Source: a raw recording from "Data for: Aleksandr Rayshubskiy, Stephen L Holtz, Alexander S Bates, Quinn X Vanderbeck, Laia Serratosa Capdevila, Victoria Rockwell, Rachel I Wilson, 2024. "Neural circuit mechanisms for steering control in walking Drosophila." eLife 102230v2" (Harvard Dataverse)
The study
The deposit holds 177 two-photon trials of 60.5 s from four experimental and four control flies. Labels suggest the collection was made to image E-PG compass neurons while pump puffs (presumably ATP) were meant to activate P-EN1 neurons through the ATP-gated channel P2X2; controls lack the P-EN1 driver. All of this is inferred.

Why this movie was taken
It is one control trial of many, not chosen for what it shows. Living fly, inferred tethered on a ball; walking is not shown. Top: green is channel 1 (inferred GCaMP6f in E-PG neurons, brighter when calcium rises), magenta the red detector (source unknown). Bottom: green dF/F of the same field, black-red-yellow-white for 0 to 2.8; baseline is each pixel's 20th percentile. Central complex; neuropil not named, orientation and scale unknown. 250 frames, 0.2420 s each, 0 to 60.5 s; each averages 3 volumes of 16 planes, so depths overlap. Smoothed, no motion correction: brain movement can change dF/F, and mottling in dim recordings is mostly noise. Inferred puffs: 2.6, 9.1, 15.7, 22.4, 29.3, 34.5, 40.2, 46.1, 51.6, 57.2 s; substance, dose and site not recorded.

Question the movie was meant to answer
Without the P-EN1 driver, does the green signal change over the trial, where, and does any change relate to the puff times?

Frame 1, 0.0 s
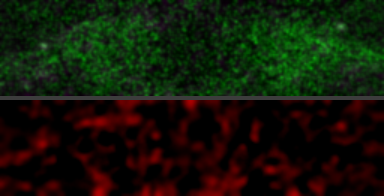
The E-PG neurons are the fly's compass cells. From other work, each takes input in one wedge of the ring-shaped ellipsoid body and sends its axon to one glomerulus of the protocerebral bridge and to the gall; their activity forms a single bump that moves round the ring as the fly turns, and appears in the bridge as two bumps, one on each side (PMC5440168). P-EN1 neurons read that activity in the bridge together with turning signals, then project back to the ellipsoid body with an offset, pushing the bump round. Opening P2X2 in P-EN1 cells with ATP should therefore displace the E-PG bump. This fly lacks the P-EN1 driver, so the trial tests what puffs do without that route, while spontaneous compass activity may continue.

Before the first inferred puff at 2.6 s, the presumed GCaMP6f labels two broad, dim lateral territories around a darker middle, each continuing outward into a fibre tract. This is most likely the ellipsoid body seen obliquely: the same line imaged in other flies of this collection shows a ring with a dark hole and similar tracts. Here the two limbs would lie in the field, with the arc joining them at or beyond its lower edge. Resting brightness partly reflects how much labelled neurite is present. The dF/F is low and scattered, mostly noise, so no bump can be resolved yet.

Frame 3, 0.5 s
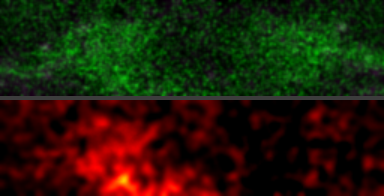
Calcium rises in E-PG neurites on one side only, about 2 s before the first inferred puff, so no puff in this trial explains it. The rise is abrupt: at 0.2 s that limb of the ring shows little beyond mottling, but by 0.5 s a broad, continuous patch of it has higher dF/F, reaching roughly 1.5 near the lower edge and extending along that edge toward the midline. Its raw GCaMP6f signal brightens too, while the opposite limb shows no comparable rise. GCaMP6f is fast enough to report a burst of spiking or synaptic drive on this timescale.

Recurrent compass activity that strengthens or moves could do this without P-EN1 stimulation. In the ellipsoid body a heading bump is a single patch, so one-sided activity is what a bump sitting on one limb should look like. The brain hardly moves in the plane of the image during the rise, so displacement is a poor explanation, although one frame cannot establish a lasting response.

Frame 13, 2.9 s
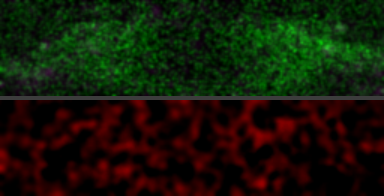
The one-sided calcium rise was a transient, and E-PG neurites on that side returned to near baseline without help from a puff. The patch was strongest at 0.7 s, still strong at 1.0 s, then lost almost half its signal by 1.2 s and most of the rest by 1.5 s; a weak remainder lingered at the lower and midline-facing margin until about 2.4 s. Such a fall fits GCaMP6f reporting a brief bout of drive that ended, with calcium then being pumped out and buffered. Around its peak the rise reached along the lower edge to the midline, as it would if the bump lay partly on the arc joining the two limbs. No rise appears on the opposite limb as this one fades, so a bump crossing to the other side is not shown.

At 1.0 to 1.2 s the rise also formed a thin band along the limb's outer margin. Little in-plane movement accompanies it, so active neurites there are possible, though a change of depth cannot be excluded.

At 2.9 s, about 0.3 s after the first inferred puff, the opposite limb is slightly brighter, but its dF/F barely exceeds the mottling. No clear puff response is visible yet.

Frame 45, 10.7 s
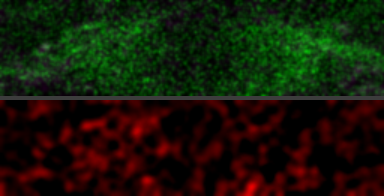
E-PG neurites on the side of the opening transient become active again in brief bouts, while the opposite limb stays near its mottled baseline. A weak, patchy rise at 4.1 to 4.6 s has largely gone by 5.6 s; the brain is slightly displaced then, so part of it may be movement. A diffuse rise near the outer margin at 6.8 s gives way by 8.0 s to a more compact patch nearer the midline, with dF/F a little above 1. Over the next 0.7 s this patch strengthens along the lower edge and edges toward the midline. GCaMP6f brightens there in the raw signal too while the tissue keeps its place, so calcium explains this better than movement.

The inward drift could be compass activity passing between neighbouring E-PG cells round the ring, though separate bouts would look similar.

The strongest signal comes about 6 s after the first puff. It is already falling at 9.0 s, just before the second (9.1 s), and has faded by 9.5 s. At 9.5 and 10.7 s there is no clear rise. Recurrent spontaneous drive therefore fits better than a fixed puff response, though two puffs cannot settle it.

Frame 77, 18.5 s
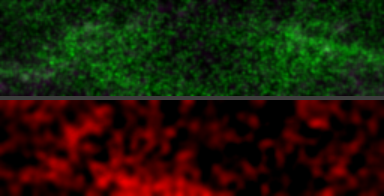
E-PG neurites on the previously active side have two bouts in quick succession. From 10.7 to 15.6 s the tissue shows only patchy, low rises. At 15.8 s a compact patch in the midline-facing part of that limb appears with dF/F of about 1; it strengthens at 16.0 s, and by 16.3 s the strongest signal has moved along the lower edge to the midline. That is the path a compass bump would take along the arc joining the two limbs, but it does not reach the other side and is mostly gone by 17.3 s. A second bout builds from 17.5 s and peaks at 18.0 s near 1.5. At 18.5 s it survives as a band along the lower edge that reaches the midline. Raw GCaMP6f brightens in both bouts and the tissue barely moves, so calcium entry is likelier than displacement.

The first bout is absent just before the third inferred puff (15.7 s) and present in the quarter-second after it, so a prompt response is possible. That is early for ATP to spread and GCaMP6f to rise this far, and the first two puffs had no such partner; chance would look the same. The second bout, 2.3 s after the puff, has no obvious trigger.

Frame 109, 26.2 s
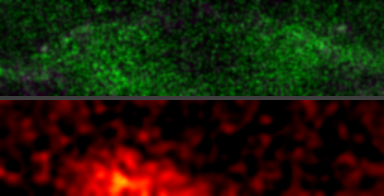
E-PG neurites on the same side fire another bout, among the strongest since the opening transient, after several quiet seconds. The lower-edge signal at 18.5 s is gone by 19.7 s, and apart from a brief weak rise near 20.9 s only low, scattered signal remains through 25.0 s. From 25.3 s that edge climbs for about a second, and by 26.2 s a broad patch reaches dF/F of roughly 1.5, with brighter raw GCaMP6f. The tissue hardly moves over the last steps, so a calcium rise is likelier than displacement. A ramp of this kind suggests drive that builds within the active cells or a bump moving into view. The patch runs off the field and reaches the midline along the lower edge, so the active neurites probably continue on the arc below.

By contrast, thin bands along the upper edges of both limbs at 23.6 s go with a small bulk shift of the brain, which begins around the fourth puff (22.4 s) and has reversed by 24.4 s.

The bout peaks at least 3.8 s after that puff, with no constant delay across puffs, which still favours spontaneous drive. The opposite limb stays quiet.

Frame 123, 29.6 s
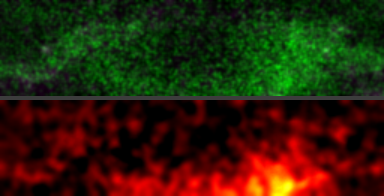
The E-PG activity crosses the midline and switches on the previously quiet side of the ring. The earlier bout declines slowly, still more than half its peak at 26.7 s and weakly present until about 28.2 s, with a short lull near 28.4 s. From 28.7 s a weak rise returns along the lower edge on the first side and reaches the midline; by 29.2 s it is clear there while the far limb is still at baseline. At 29.4 s both midline and far limb begin to brighten, and by 29.6 s the midline arc is at its brightest of the trial so far and the newly active limb reaches dF/F of about 2, with brighter raw GCaMP6f. First side, midline, then second side, within about half a second, is the sequence expected of one compass bump moving round the ellipsoid body. The brain barely shifts, so displacement does not explain it.

The fifth puff (29.3 s) falls within this crossing. The lower arc was already active beforehand, so the puff did not start the movement, but the jump in strength on the far side follows it by about 0.3 s. Coincident compass activity, mechanical disturbance or a P-EN1-independent effect of the puff could add to it.

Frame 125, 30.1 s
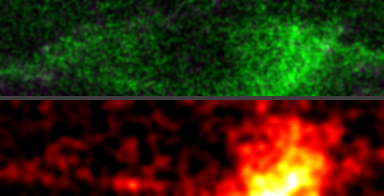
E-PG neurites in the newly active limb keep gaining calcium, and the response spreads from the lower edge through most of that limb. Over 0.5 s its dF/F climbs from about 2 to near the display's 2.8 ceiling at the core, while a weaker rise reaches the upper part and raw GCaMP6f brightens along a broad strip. Sustained spiking or synaptic drive would build calcium this way. The spread could mean that more neurites join in, or that the bump is still moving up the limb.

Behind it the signal is withdrawn in order: the midline band halves as the patch grows, and the weak lower-edge activity left on the first side is fading. One site losing calcium as the next gains it is what competition within a single-bump network should produce, with inhibition holding down cells away from the bump. In-plane movement is small, so displacement explains little of this.

The response is still growing 0.8 s after the fifth puff. A P-EN1-independent puff effect remains possible, but a spontaneous compass bout could look the same.

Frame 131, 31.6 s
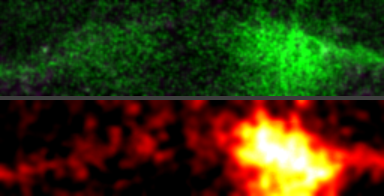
E-PG neurites in the newly active limb are being driven continuously, and the strongest activity moves from the lower edge toward the upper, midline-facing part. From 30.9 s much of the limb is near the 2.8 display ceiling, and it stays there through 31.6 s while raw GCaMP6f remains bright. Because this indicator usually decays within a fraction of a second, such a plateau suggests continued spiking or synaptic input rather than one burst fading away. By 31.6 s the lower edge has dropped below the core. The tissue moves far less than the activity does, so this is probably the bump continuing round the ring among neighbouring E-PG neurites, though clipping hides finer changes. The midline and the opposite limb have fallen to baseline, as expected if only one bump is sustained.

The tract leading outward from this side brightens with the patch, and a fainter strip on the opposite tract does too. These are probably E-PG processes carrying the activity out of the ring; a small change of depth cannot be excluded.

The plateau persists 2.3 s after the fifth puff. Recurrent compass activity could sustain it, but a slow P-EN1-independent puff effect remains possible.

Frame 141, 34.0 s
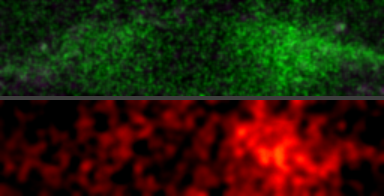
E-PG neurites in the active limb reach their strongest signal near 32.6 to 32.8 s, then lose their drive and calcium falls quickly. Until then the patch keeps moving away from the lower edge into the upper, midline-facing part of the limb, and the area at the 2.8 ceiling grows; by 33.5 s it has shrunk below the ceiling, and at 34.0 s only a patchy rise near 1 remains, with raw GCaMP6f about half as bright. A fall within about 1.2 s fits calcium clearance after spiking or synaptic input stops. From 32.6 s it fades in place, with no matching rise opposite, so the bump weakens here rather than visibly moving on.

Fibres of the tracts and upper margin brighten on both sides around 32.6 s, at the height of the bout, then fade with it. Active E-PG processes would do this; a depth change may add to it, but there is almost no in-plane movement, so the upward spread is mainly a change in which neurites are active.

The bout lasted over 4 s and collapsed before the sixth puff (34.5 s), so that puff did not end it. Its link to the fifth puff remains unresolved.

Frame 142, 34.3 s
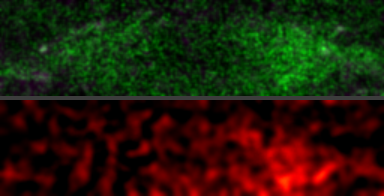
E-PG neurites in the upper part of the recently active limb finish losing calcium, while those at the lower edge hold on. In about a quarter of a second, the limb's upper, midline-facing part loses half its remaining dF/F, but the lower edge stays as bright as before or slightly brighter, and weak signal along that edge reaches toward the midline. A short streak beside it could be a single process.

GCaMP6f clearing after drive has stopped explains the upper loss. The lower edge not falling with it means input there continues or is being renewed, so the weakened bump may be sliding back down the limb. The tissue moves slightly downward between these frames, which could contribute a little, but much less than the change in the activity's position. The opposite limb stays at its mottled baseline, so activity has not passed to it.

The sixth inferred puff (34.5 s) is still about 0.2 s away, so this frame gives the state just before it: the long bout over, the lower edge still active.

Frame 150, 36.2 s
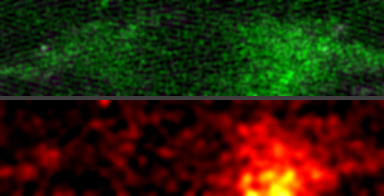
The E-PG activity slides along the lower arc to the midline and comes back. The lower edge of the recently active limb brightens at 34.5 to 34.7 s, then falls to its weakest by 35.2 s. As it falls, the midline arc brightens, and from 35.0 to 35.5 s the band along the lower edge is centred between the two limbs. By 35.7 s it is drawing back, at 36.0 s a compact patch near 2 has replaced it in the limb, and by 36.2 s the rise has spread into the upper part while the midline loses its signal. Raw GCaMP6f changes in the same places and the brain moves little, so this is calcium in successive neurites, as when a compass bump swings one way and returns with small turns. Walking is not shown, so turning is a guess.

The lower edge brightens in the frame that ends just after the sixth puff (34.5 s), and the excursion toward the midline starts within about half a second of it, while the main rise comes at 1.0 to 1.5 s. Since activity was already present at that edge before the puff, a P-EN1-independent effect is possible but not needed. The opposite limb shows no strong rise.

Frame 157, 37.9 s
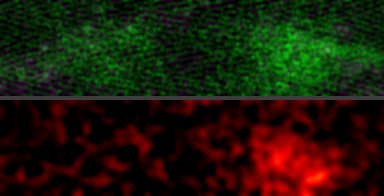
E-PG neurites in the active limb go from a brief peak to a weaker, sustained drive. The lower-edge core near 2 at 36.2 s drops to roughly 1.3 within about a quarter of a second, then much of the limb stays near 1 or a little above through 37.7 s, with raw GCaMP6f still brighter than opposite. Calcium from a single burst should mostly have cleared by then, so spiking or synaptic input probably continues at a lower rate. Activity now covers lower and upper parts of the limb together, and the midline has returned to baseline, so the bump has settled here rather than still travelling. The brightest spots change between frames and do not trace a path from cell to cell.

By 37.9 s the rise is weaker, mainly in the midline-facing part, while the outer lower part holds on. Input may be ending unevenly across neurites. From other work, the E-PG bump is stronger when flies walk faster (PMC5440168), so a weakening bump could reflect slower walking, which is not shown.

This bout is weaker than the one after the fifth puff and still lingers 3.4 s after the sixth, so no stereotyped puff response is evident.

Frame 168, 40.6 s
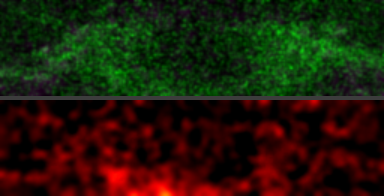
E-PG activity leaves one side and reappears on the other, along the lower edge near the midline, with the two overlapping in time. The bout after the sixth puff winds down over more than 2 s: dF/F falls to about 1 by 38.9 s, lingers in the lower half of that limb through 40.1 s, and is close to mottling by 40.6 s. That is slower than GCaMP6f clearance alone, so weak drive was probably tapering.

Neurites along the lower edge of the opposite limb and the midline are already slightly raised at 40.1 s, clearer at 40.3 s, and reach roughly 1.5 by 40.6 s, with brighter raw GCaMP6f. The growth of one as the other fades fits a compass bump passing along the arc that joins the limbs. The intermediate steps are weak, so the bump may run partly below the field. The brain holds its position over these frames, so displacement is unlikely.

The peak comes about 0.4 s after the seventh puff (40.2 s), but the rise had begun in the frame before it, so the puff probably did not start this crossing, although it could have strengthened it.

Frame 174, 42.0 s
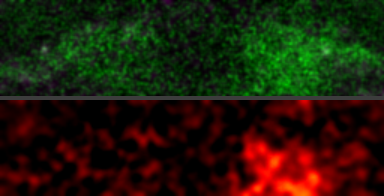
E-PG activity returns across the midline and, within about a second, rebuilds in the limb that was active after the fifth and sixth puffs. The lower-edge rise at 40.6 s shifts inward and is strongest at the midline by 40.8 s, then sinks almost into mottling at 41.1 s. The other limb shows a faint, uneven rise from 41.3 s, then a broad patch that grows up from the lower edge to roughly 1.5 by 42.0 s.

Raw GCaMP6f brightens at each place in turn and the tissue stays put from 40.6 to 42.0 s, so this is renewed calcium entry rather than displacement. First side, midline, then second side is the order already seen at 29 s, and it suits a compass bump crossing on the lower arc. The weak step at 41.1 s could be the bump dipping below the field, although two separate bouts cannot be fully excluded there.

The new rise comes 1.1 to 1.8 s after the seventh puff (40.2 s). Puffs five to seven have each fallen near a crossing or excursion at the lower arc, at differing delays and with some activity there beforehand, so a P-EN1-independent effect cannot be excluded but is not shown.

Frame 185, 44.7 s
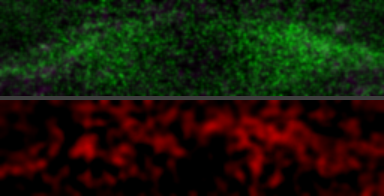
E-PG neurites in the active limb hold their drive for about two seconds, then lose it quickly. The bout is strongest along the lower edge at 42.3 to 42.5 s, near 1.7, dips at 43.0 s and recovers by 43.7 s while weaker signal reaches the upper part. GCaMP6f should decay faster than that, so spiking or synaptic input probably continued. Most of the excess is lost between 43.7 and 44.7 s, as expected when input stops and calcium is cleared.

The lower edge fades first this time and the upper part last, whereas at 34.3 s the lower edge held on longest, so these neurites do not switch off in a fixed order. A bump moving up the limb as it weakens would give this order. The midline and the opposite limb stay at baseline, so nothing shows the bump crossing; the small spot opposite lies along fibres and is within the mottling.

The eighth puff (46.1 s) is still 1.4 s away, so it did not end this bout. Activity has now stopped without a puff several times, which suits intrinsic compass dynamics.

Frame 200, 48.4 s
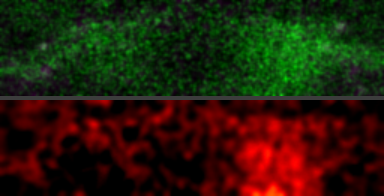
E-PG neurites in the recently active limb fire a brief, weak bout that starts before the eighth puff and outlasts it slightly, rest for about a second, then are driven again. From near baseline at 45.2 s, a diffuse rise to just under 1 fills the upper and middle part by 45.9 s, about 0.2 s before the puff (46.1 s), so no puff response is needed to start it. The signal then moves to the lower edge at 46.2 to 46.4 s and is mostly gone by 46.9 s, which suits GCaMP6f clearing after a short drive. The brain is slightly displaced at 45 to 46 s, but the rise remains when that shift is allowed for.

Only spots along the lower edge remain through 47.6 s. A rise starts there at 48.1 s, and by 48.4 s a broad patch reaches about 1, and roughly 1.5 at that edge, with brighter raw GCaMP6f, so calcium entry is likely. Active neurites may continue below the field.

This rise begins about 2 s after the puff, later than after the fifth to seventh. Recurrent compass activity fits this irregularity better than a fixed puff response, but a slow effect remains possible. The opposite limb stays quiet.

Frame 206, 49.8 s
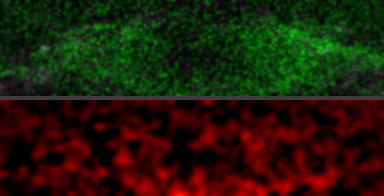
E-PG neurites in the active limb finish a short bout, and weaker activity moves along the lower edge toward the other side. The dF/F is strongest from 48.6 to 49.1 s, as the core passes from mid-limb to the lower edge and nears 2. The midline arc already brightens at 48.8 s. The limb then falls to scattered remnants by 49.6 s, a drop fast enough for GCaMP6f clearing after spiking or synaptic input ends, while the midline stays raised. The thin streak reaching the upper edge at 49.1 s could be an active process.

By 49.8 s a weak band runs along the lower edge across the midline and onto the first side, where signal is rising as the other limb loses it. Raw GCaMP6f brightens slightly there too and the tissue holds still, so this is more likely a weakened compass bump passing along the arc, in the reverse direction to the crossing at 29 s, than displacement. The outer tract, still bright in raw GCaMP6f, has little dF/F, so it mainly reflects dense labelling.

The bout ends 1.8 s or more before the ninth puff (51.6 s), so that puff neither stopped it nor started the crossing.

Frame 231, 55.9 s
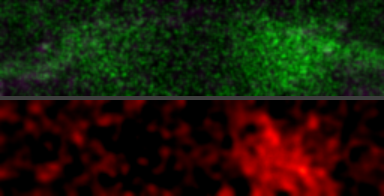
E-PG activity lingers weakly on the first side of the ring, then returns to the other limb and is driven twice, the second time across a wider area. From 50.1 to 50.8 s the lower part of the first limb holds a low but consistent rise as the far limb falls to baseline, completing the weak crossing from the last bout; it has gone by 51.0 s. The far limb's lower edge brightens again by 51.3 s, shortly before the ninth puff (51.6 s), so the faint rise seen there at 51.8 s was not started by it. A patch in the lower half stays just under 1 around 53.0 s, but has largely faded by 53.9 s. Most of the limb is raised by 54.9 s, partly perhaps because the brain is slightly displaced then, and by 55.9 s this gathers into a patch near 1 from mid-limb to the lower edge.

Raw GCaMP6f brightens there after the tissue has nearly settled, so calcium entry is likely. Renewed spiking or synaptic drive, as in recurrent compass activity, would explain it.

The strongest signal comes 4.3 s after the puff and is far weaker than after the fifth, so no stereotyped response emerges.

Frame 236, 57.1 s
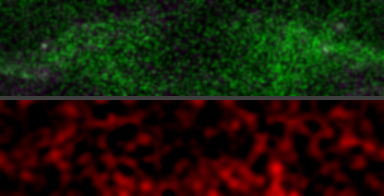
E-PG neurites in the active limb finish a stronger bout than the one building at 55.9 s, and the signal withdraws toward the lower edge and then weakly toward the midline. By 56.1 s the upper part has begun to fade while the lower half passes 1; at 56.4 s a small spot on the edge nears 2. The remaining patch then shrinks to that edge by 56.9 s and is almost lost in mottling at 57.1 s, with raw GCaMP6f dimmer. Loss within about 0.7 s suits calcium clearance after spiking or synaptic input stops.

Along the lower edge the midline is slightly raised from 56.4 s and stays so as the limb fades, with a trace of signal on the first side. The retreat resembles that at 48.6 to 49.8 s, so compass activity may again be passing along the arc joining the limbs. It is much weaker here, and the brain shifts slightly at 57 s, so a crossing is only suggested.

The bout ends just before the tenth puff (57.2 s), so that puff did not stop it.

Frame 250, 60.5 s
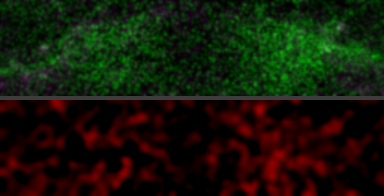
E-PG neurites in the active limb stay quiet across the tenth puff (57.2 s), then receive one last weak drive. A low rise at the midline part of the lower edge lasts until about 57.6 s, and only mottling and faint lower-edge signal remain through 58.8 s. By 59.3 s a patch of dF/F near 1 rises from that edge into the upper part; at 60.0 s it is still present, strongest from mid-limb downward, and by 60.5 s it is fading. Raw GCaMP6f brightens there too and the tissue moves little as it builds, so calcium entry is likely. The opposite limb stays quiet.

The rise starts 1.6 to 2.1 s after the puff. Over the trial, signal changes without the P-EN1 driver, at first mostly on one side and after 29 s mostly on the other, with passages along the lower arc between them. Bouts start every few seconds, including before puffs, so some should follow a puff by chance. A single compass bump that waxes, wanes and moves round the ellipsoid body explains this most simply, though one trial cannot exclude a P-EN1-independent effect.

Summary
E-PG neurons carry the fly's heading estimate. From other work, their activity forms one bump in the ring-shaped ellipsoid body, which P-EN neurons help shift as the fly turns (PMC5440168). Here the P-EN1 driver is absent, yet presumed GCaMP6f reports repeated bouts of E-PG calcium in two limbs of what is most likely the ellipsoid body, seen obliquely and cut off by the field. An abrupt rise at 0.5 s in one limb preceded the first puff. The same limb was active again near 8.5, 16.0, 18.0 and 26.2 s. At 29.2 to 29.6 s the activity moved along the lower edge across the midline to the opposite limb, climbed it, and stayed near or above the 2.8 display ceiling until about 33 s before collapsing by 34.0 s. Later bouts were mostly there (36.0 to 38, 41.5 to 43.7, 48.4 to 49.1, 56.1 to 56.6 and 59.3 to 60.0 s), with an excursion to the midline at 35.0 to 35.5 s, a visit to the first side at 40.1 to 40.8 s and back, and a weak crossing to it at 49.6 to 50.8 s. As one place loses signal the next gains it, and brain movement is small at these times, so a single moving, waxing and waning compass bump is the simplest explanation. Walking is not shown.

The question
Mostly answered for where and whether, not for puffs. Without the P-EN1 driver the signal clearly changes, in two lateral limbs and the arc between them, usually one place at a time: compare 26.2, 29.6 and 31.6 s. No consistent link to puffs appears. Rises began before a puff at 0.5, 40.1, 45.9 and 51.3 s, one peaked at least 3.8 s after a puff at 26.2 s, and bouts ended without one at 34.0 and 44.7 s. Prompt changes did follow the third puff (within about 0.3 s) and the fifth (about 0.3 s, though the arc was active beforehand). Across the ten puffs, overall signal in the next second rose no more than at shuffled times (p about 0.4). Its spatial pattern changed somewhat more (p = 0.04, uncorrected); this did not hold clearly in two other control trials (p = 0.10 and 0.75), whereas one trial with the driver gave p = 0.01. Chance or a weak P-EN1-independent effect could explain this trial.

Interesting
1. Strong activity is one-sided and crosses the midline along the lower arc. A single ellipsoid-body bump does this; the bridge should show a partner on the other side. Recordings of the same line in other flies show a ring with a dark hole, and one control with no logged puff shows a bump sweeping between the sides. Confidence is high for the pattern, fairly high for the anatomy. Registered single-plane stacks with a neuropil stain would test it.

2. Activity changed its preferred side after about 29 s, and the 29.6 to 33.5 s bout outlasted expected GCaMP6f decay. The bump may have moved to a new heading, with sustained drive. Bump strength also rises with walking (PMC5440168), so bouts may mark walking and gaps rest. Confidence is moderate for continued input, low for heading. Ball tracking, visual cues and motion-corrected imaging would test this.

3. Puffs three, five, six and seven each fell within about a second of raised activity on the arc between the limbs. Some of that activity began before the puff, and this was noticed afterwards, so chance is likely; mechanical disturbance, P2X2 expressed without its driver, or ATP acting through endogenous signalling are alternatives. Confidence is low. Saline and sham puffs, randomised timing, and comparison with shuffled puff times across all control trials would separate these.

